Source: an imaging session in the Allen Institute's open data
# The response of VIP interneurons to a stream of moving dots builds over ten minutes

When a stream of moving dots began after two minutes of darkness, the VIP interneurons of this mouse's visual cortex fell nearly silent within six seconds. Over the next ten minutes they came partly back, increasingly locked to each presentation. Their response more than doubled and stayed up for the remaining forty minutes.

The change was sharpest in the rostrolateral area. At first its VIP cells ignored the dots and became active when most of the screen stayed dark. Later the same cells followed the dots and had lost most of their response to the dark gaps. A five-minute experiment and a fifty-minute experiment would have given very different descriptions of them.

## The circuit and the experiment

VIP cells, named for the vasoactive intestinal peptide they make, are inhibitory neurons that mainly inhibit other inhibitory neurons. Their best-known targets are somatostatin cells, which inhibit pyramidal cells and also inhibit VIP cells in return. Active VIP cells are therefore thought to release the local circuit from inhibition. In primary visual cortex they are known to respond to locomotion and to small or faint stimuli, and strong gratings suppress them (Dipoppa et al., 2018, Neuron; Millman et al., 2020, eLife).

This session followed 107 active VIP cells for 69 minutes in one five-month-old female mouse, using two-photon imaging of the calcium indicator GCaMP6f. Thirty lay in primary visual cortex (V1), 36 in the posteromedial area (PM), 20 in the lateromedial area (LM) and 21 in the rostrolateral area (RL). All four areas were imaged together, each at one site 0.4 millimetres across and about 160 and 280 micrometres deep. The mouse was head-fixed on a wheel and had no task. It mostly shuffled and seldom ran.

It saw twelve minutes of small grating patches, then two minutes each of full-screen gratings, a grey screen and a black screen. Then came 2,024 presentations of bright moving dots over 51 minutes, each lasting one second with half a second of darkness after it. Either all the dots moved together or 60% did, or occasionally none. Usually dots filled the screen, often with a central patch moving in a different direction from its surround. On a random fifth of trials only the small patch appeared.

Activity is given as a percentage of a cell's resting fluorescence. A response is the change from just before the stimulus. Only VIP cells were recorded, so every statement about other cell types is inference.

## 1. Full-screen patterns hold VIP cells down

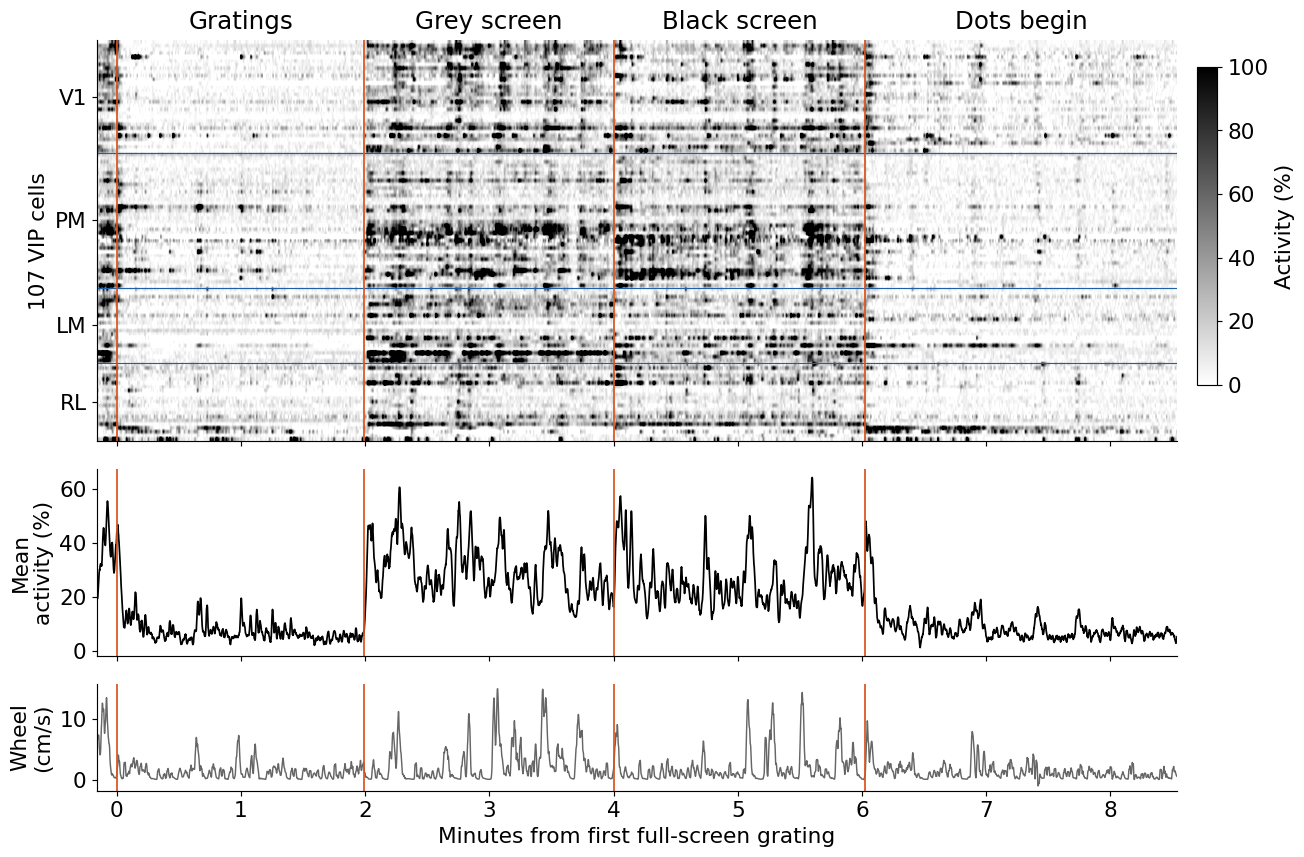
Each row above is one cell, with the population average and wheel speed below. VIP cells averaged 30% above their quiet floor on grey and 26% on black, but only 7% during the full-screen gratings. Small patches had left them at about 26%. Seventy-nine cells were reliably less active with gratings than with grey, and two were more active. The difference remained when the wheel was nearly still, at 6% against 29%. Light level mattered little: the pupil was 2.6 times wider on black than on grey, yet activity was similar.

The activity came in calcium transients about one second wide, probably bursts of spikes. The median cell produced 3.6 large transients a minute on grey. After the first few seconds of gratings, about 70 cells produced none.

Suppression by gratings is the standard result, seen here in all four areas. The dots had a similar effect, after a short delay. Activity stood at 46% during the first presentation, 34% during the third and 11% during the fifth. Even late in the hour it averaged only 16% while dots were on the screen, and two seconds of near darkness let it sink to about 6%. The dot responses described below thus ride on a strongly lowered background. The usual explanation is that large patterns recruit somatostatin cells, which inhibit VIP cells. Whatever holds them down here must outlast the pattern by seconds.

## 2. The response to dots builds over minutes

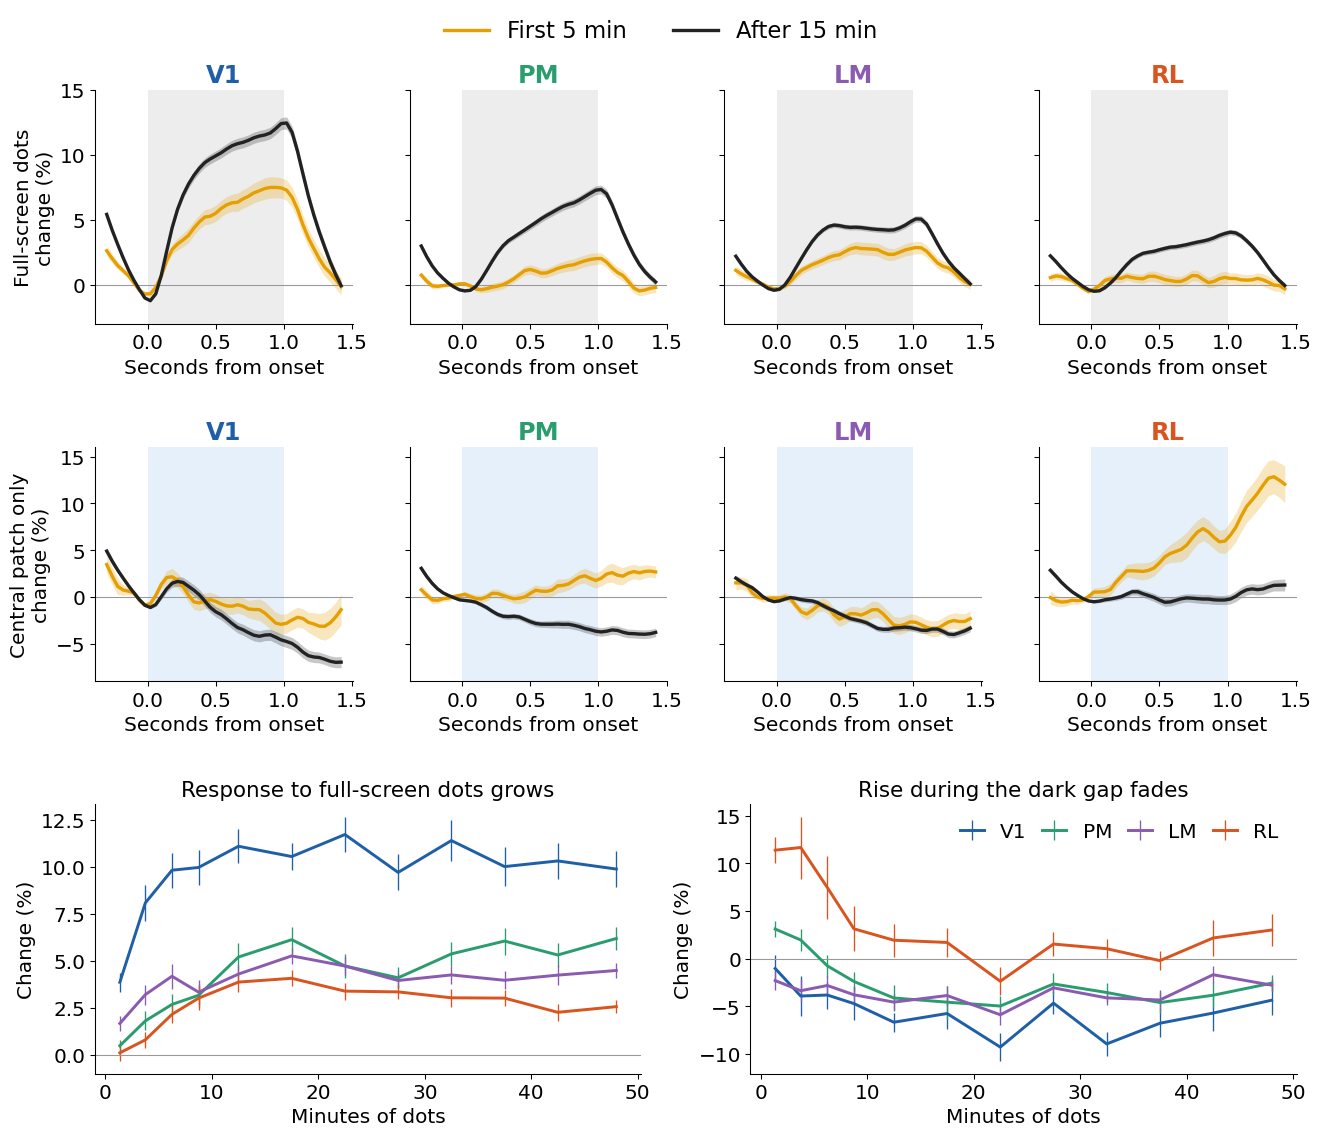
The top row shows responses to full-screen dots early and late, and the lower left panel shows their growth. Leaving aside the opening twelve seconds, the average response was 2.7% in the first five minutes and 6.2% after the fifteenth minute. V1 and LM followed the dots from the first minute. V1 rose from 6.1% to 10.5%, and LM from 2.5% to 4.4%. The other two areas started from almost nothing: PM rose from 1.2% to 5.5%, and RL from 0.5% to 3.1%. The time constants lay between about 2.5 minutes in V1 and 6.5 minutes in PM, each uncertain by a minute or two.

Thirty-one cells responded detectably in the first five minutes, almost none of them in RL. In equally large sets of later trials, 65 to 82 did. Thirty-eight cells grew reliably and only two shrank.

The screen's brightness and the cells' resting fluorescence held steady during the growth. The pupil was the same size early and late, and the mouse moved slightly less later. The growth remained in every area after allowing for movement, pupil and gaze. One comparison is less supportive. On trials with little movement, PM, LM and RL still grew, but V1 hardly did (6.0% to 6.5%, with only 24 early trials). In V1, what grew may be the response during movement.

The cells did not tire over seconds either. When the dots repeated the preceding direction, responses in V1, PM and LM were 1.3 to 1.8 percentage points larger. V1 and PM also kept climbing throughout each presentation. Late in the session V1 and LM reached half their peak in 0.22 seconds, RL in 0.30 and PM in 0.36.

VIP cells are known to sensitise during ten seconds of continuous stimulation (Heintz et al., 2022, Nature Communications). The growth here is far slower. One guess is that the inhibition recruited by the dots wears down with repetition and uncovers excitation that was always present. Another is that the retina was adjusting after two minutes of darkness. The pupil's widening during dark gaps also grew, from 34% to 51%, so the change was not confined to cortex. This session cannot separate the two explanations.

## 3. RL cells begin by filling the gaps

When only the central patch appeared, most of the screen stayed dark for two seconds instead of half a second. The middle row and lower right panel of the figure above show these trials.

On the 29 such trials in the first five minutes, RL cells climbed through the gap and were up by 11.5% just before the next presentation was due. One cell supplied about a third of that average, but the median cell rose by 7.5%, and 13 of the 21 climbed reliably. The climb was just as large when the mouse barely moved. PM rose by 2.6%. V1 and LM fell, but their cells looked closer to the patch, so for them the gap was less empty.

After fifteen minutes the average RL climb had shrunk to 1.0% and the median to about 2%, although nine cells still climbed detectably. PM now fell along with V1 and LM. The change took place within individual cells. In the thirteen early climbers, the gap response dropped from 15% to 3%, while the dot response rose from 0.9% to 3.3%. Twelve of them ended up responding reliably to the dots.

The climb resembles the ramp that VIP cells produce when an expected image is omitted. In trained mice, however, VIP cells ramp between familiar images and are driven by novel ones (Garrett et al., 2020, eLife). Here ramping came first and stimulus drive later, although over minutes rather than days, and this mouse may have seen the dots before. A learned expectation should strengthen as the rhythm repeats, and this signal faded. That fits evidence that such ramps reflect recovery from the preceding stimulus and need no prediction (Huang et al., 2026, Science Advances), though surprise at the gaps would also fade as they became familiar.

One simple reading is a rebound from inhibition. If that inhibition weakens over minutes, the rebound would shrink as the dot response grows. RL also reached one of its highest peaks of the four blank minutes 1.6 seconds after the grey screen turned black. That was a single event, though, and the cells it drove most were not especially the strongest climbers.

## 4. Many receptive fields are holes

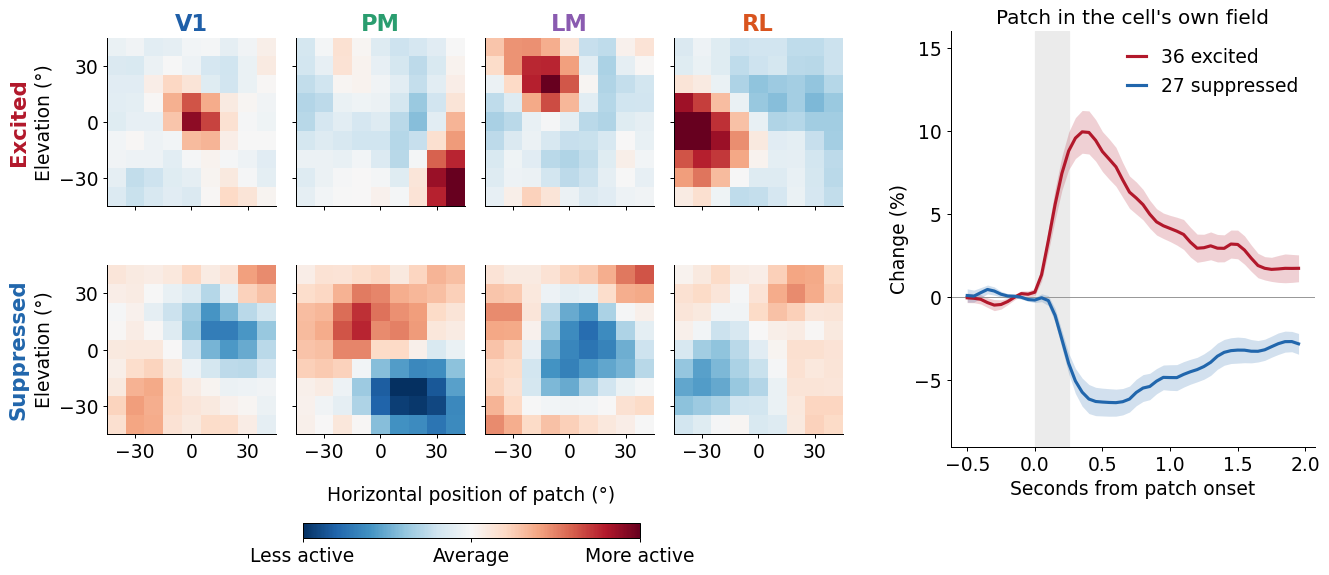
The maps show eight clear examples of how VIP cells responded to small gratings at different positions. The curves show the average time course for each kind of field.

Sixty-three cells had a reliable receptive field. In 36, its strongest feature was a spot of excitation. In the other 27 it was a hole, a region where a patch lowered activity compared with patches elsewhere. In about nine cells out of ten, a spot or hole found in half of the trials kept its sign in the other half. Many cells had a hole flanked by excitation, so the two kinds overlap. Both occurred in every area. Holes dominated in PM (13 of 20 fields) and spots in RL (13 of 17).

Holes were wider than spots, with a median width at half height of 39 degrees against 24. Many spots lay at the edge of the mapped region, but the difference held without them. Fluorescence also changed later in holes, reaching half strength at 0.25 seconds against 0.15, and was still half suppressed 1.7 seconds after a quarter-second patch began. This slowness probably belongs mostly to the indicator, which falls more slowly than it rises. In firing estimated from the fluorescence, suppression arrived no later than excitation.

Cells with holes were the more active on grey, which also makes a hole easier to detect. They lost a median 29 percentage points under full-screen gratings, against 10 for cells with spots.

The suppression of VIP cells therefore has a place in the visual field, which a brain-wide drop in arousal would not have. Its greater width would fit inhibitory neurons that pool over a larger region. If so, a high-contrast object would withdraw much of the VIP activity from its own part of the cortical map while sparing more distant parts.

## 5. Direction matters little, but LM registers conflicting motion

Seventy-eight cells distinguished the four main directions of full-screen motion, but weakly. Direction explained a median 1.4% of their trial-to-trial variance. Together the 107 cells identified the direction on 65% of held-out trials, where chance is 25%. The mouse itself moved differently for different directions, and allowing for its wheel and eye movements lowered this to 53%. Upward motion was the least effective, giving 4.2% against about 6% for the other directions. The strong front-to-back preference reported for faint gratings in V1 (Millman et al., 2020) did not appear there with these bright dots, although three cells in LM and RL showed it strongly.

The cells did not need coherent motion at all. Dots moving every which way gave 7.0%, and dots moving together gave 5.7%, a difference within the noise.

LM cells did respond to the relation between patch and surround. With fully coherent dots, their response was 1.9% when the two directions differed by 45 degrees. It was 3.7% at 90 degrees, 4.6% at 135 and 4.1% when they were opposed. Seventeen of the 20 cells leaned this way, five reliably. The effect held in both halves of the session and after allowing for each direction separately, and the mouse's movement showed no such pattern. It weakened when only 60% of the dots moved together. V1 had a less certain trend, from 8.0% to 11.3%, and PM and RL had no reliable effect.

A plausible mechanism is that a surround moving with the centre recruits the most inhibition, so disagreement frees VIP cells. They could then help a moving object stand out from its background. Two facts limit this reading. A completely uniform field gave 2.9% in LM, so it was not the weakest stimulus. Also, the recorded PM and RL cells looked a median 38 degrees away from the patch, so their indifference may reflect position and not a difference between areas.

## 6. The dots make the mouse step, and VIP cells respond with or without the step

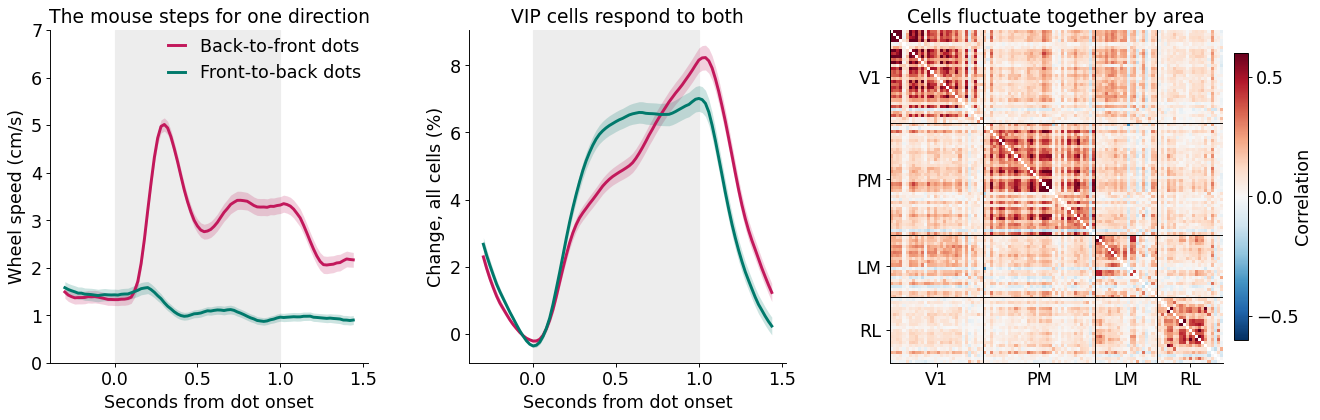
The left and middle panels compare the mouse and its VIP cells for two opposite directions. Dots moving from back to front, as inferred from the usual screen layout, made the mouse lurch forward. The step began after about 0.15 seconds and peaked at 0.3 seconds, adding 3.6 centimetres per second. It occurred on 78% of those trials, and on about half of trials with upward dots. Front-to-back dots were followed by a step on only 17%, no more often than the patch alone. The step was as large at the end of the hour as at the start.

Mice are known to steer reflexively when dots start moving (Kirkels et al., 2018, Scientific Reports). This may be a related reflex, since back-to-front flow is what an animal sees when it slips backwards.

Because VIP cells are known to follow locomotion, their dot response could have been merely a response to stepping. It was not. The population responded by 6.0% to the direction that caused most steps and by 6.1% to its opposite, although the first response peaked later. On 119 trials with a motionless wheel it still responded by 4.0%.

Movement did scale the response, most strongly in V1 and PM. Between quiet and moving trials of the same direction late in the session, V1 went from 5.8% to 13.1% and PM from 3.0% to 6.6%. LM rose only from 5.1% to 6.5%, and RL stayed near 4%. Yet during the small grating patches, movement had raised activity in all four areas by 10 to 13 percentage points, reliably so in 83 of the 107 cells. The familiar boost from locomotion therefore reached every area, but how much of it showed depended on what was on the screen.

## 7. Neighbouring VIP cells surge as a group

A single VIP cell was an unreliable reporter of the dots. Even late in the session, the median cell rose clearly above measurement noise on only 8% of presentations, or 21% in V1. Much of the activity came in shared surges lasting a few seconds. In the tenth of trials when an area most exceeded its usual response, 35% to 50% of its cells were well above their own average, about twice as many as if the cells were independent. On other trials 3% to 6% were.

The right panel above shows that these fluctuations were largely local. With the effects of stimulus, movement, pupil and gaze removed, the activity of two cells in one area had an average correlation of 0.21. Cells in different areas had 0.08, and chance was zero. Coupling was strongest in V1 and PM. LM cells were hardly more coupled to each other (0.12) than to V1 cells (0.11). Within a site, coupling declined gently with distance, from 0.25 within 75 micrometres to 0.18 beyond 300. With one site per area, the groups could be whole areas or just patches of nearby cortex.

The stimulus predicted 4% of the median cell's variance on held-out trials, and adding behaviour raised this to 14%. Adding the VIP cells of the other three areas gave 19%. Adding the cell's own neighbours instead gave 35%. Neighbours were the better guide for 101 of the 107 cells.

The grouping persisted on the black screen, at 0.21 within areas against 0.09 between them, so it did not depend on neighbours seeing the same dots. Cells at different depths in one area were less tightly coupled, at 0.15. Some of the coupling could be optical, since light spreads between neighbours and the two depths also bled slightly into each other.

Mutual inhibition with somatostatin cells could produce this pattern. A few active VIP cells would weaken the inhibition on their neighbours and let them join in. Shared local excitation or a patchy release of acetylcholine would fit too.

## What the session suggests

In this one mouse, VIP cells carried much more than a common arousal signal. Their activity depended on where contrast fell in the visual field, on the state of their own patch of cortex, and on how long the stimulus had been running. One working hypothesis covers most of it: visual patterns both excite VIP cells and recruit a broader inhibition onto them, and that inhibition loosens over minutes of repetition. It predicts that somatostatin cells would respond less to these dots over the same ten minutes. Starting the dots without the preceding darkness would help show how much of the change belongs to the eye.

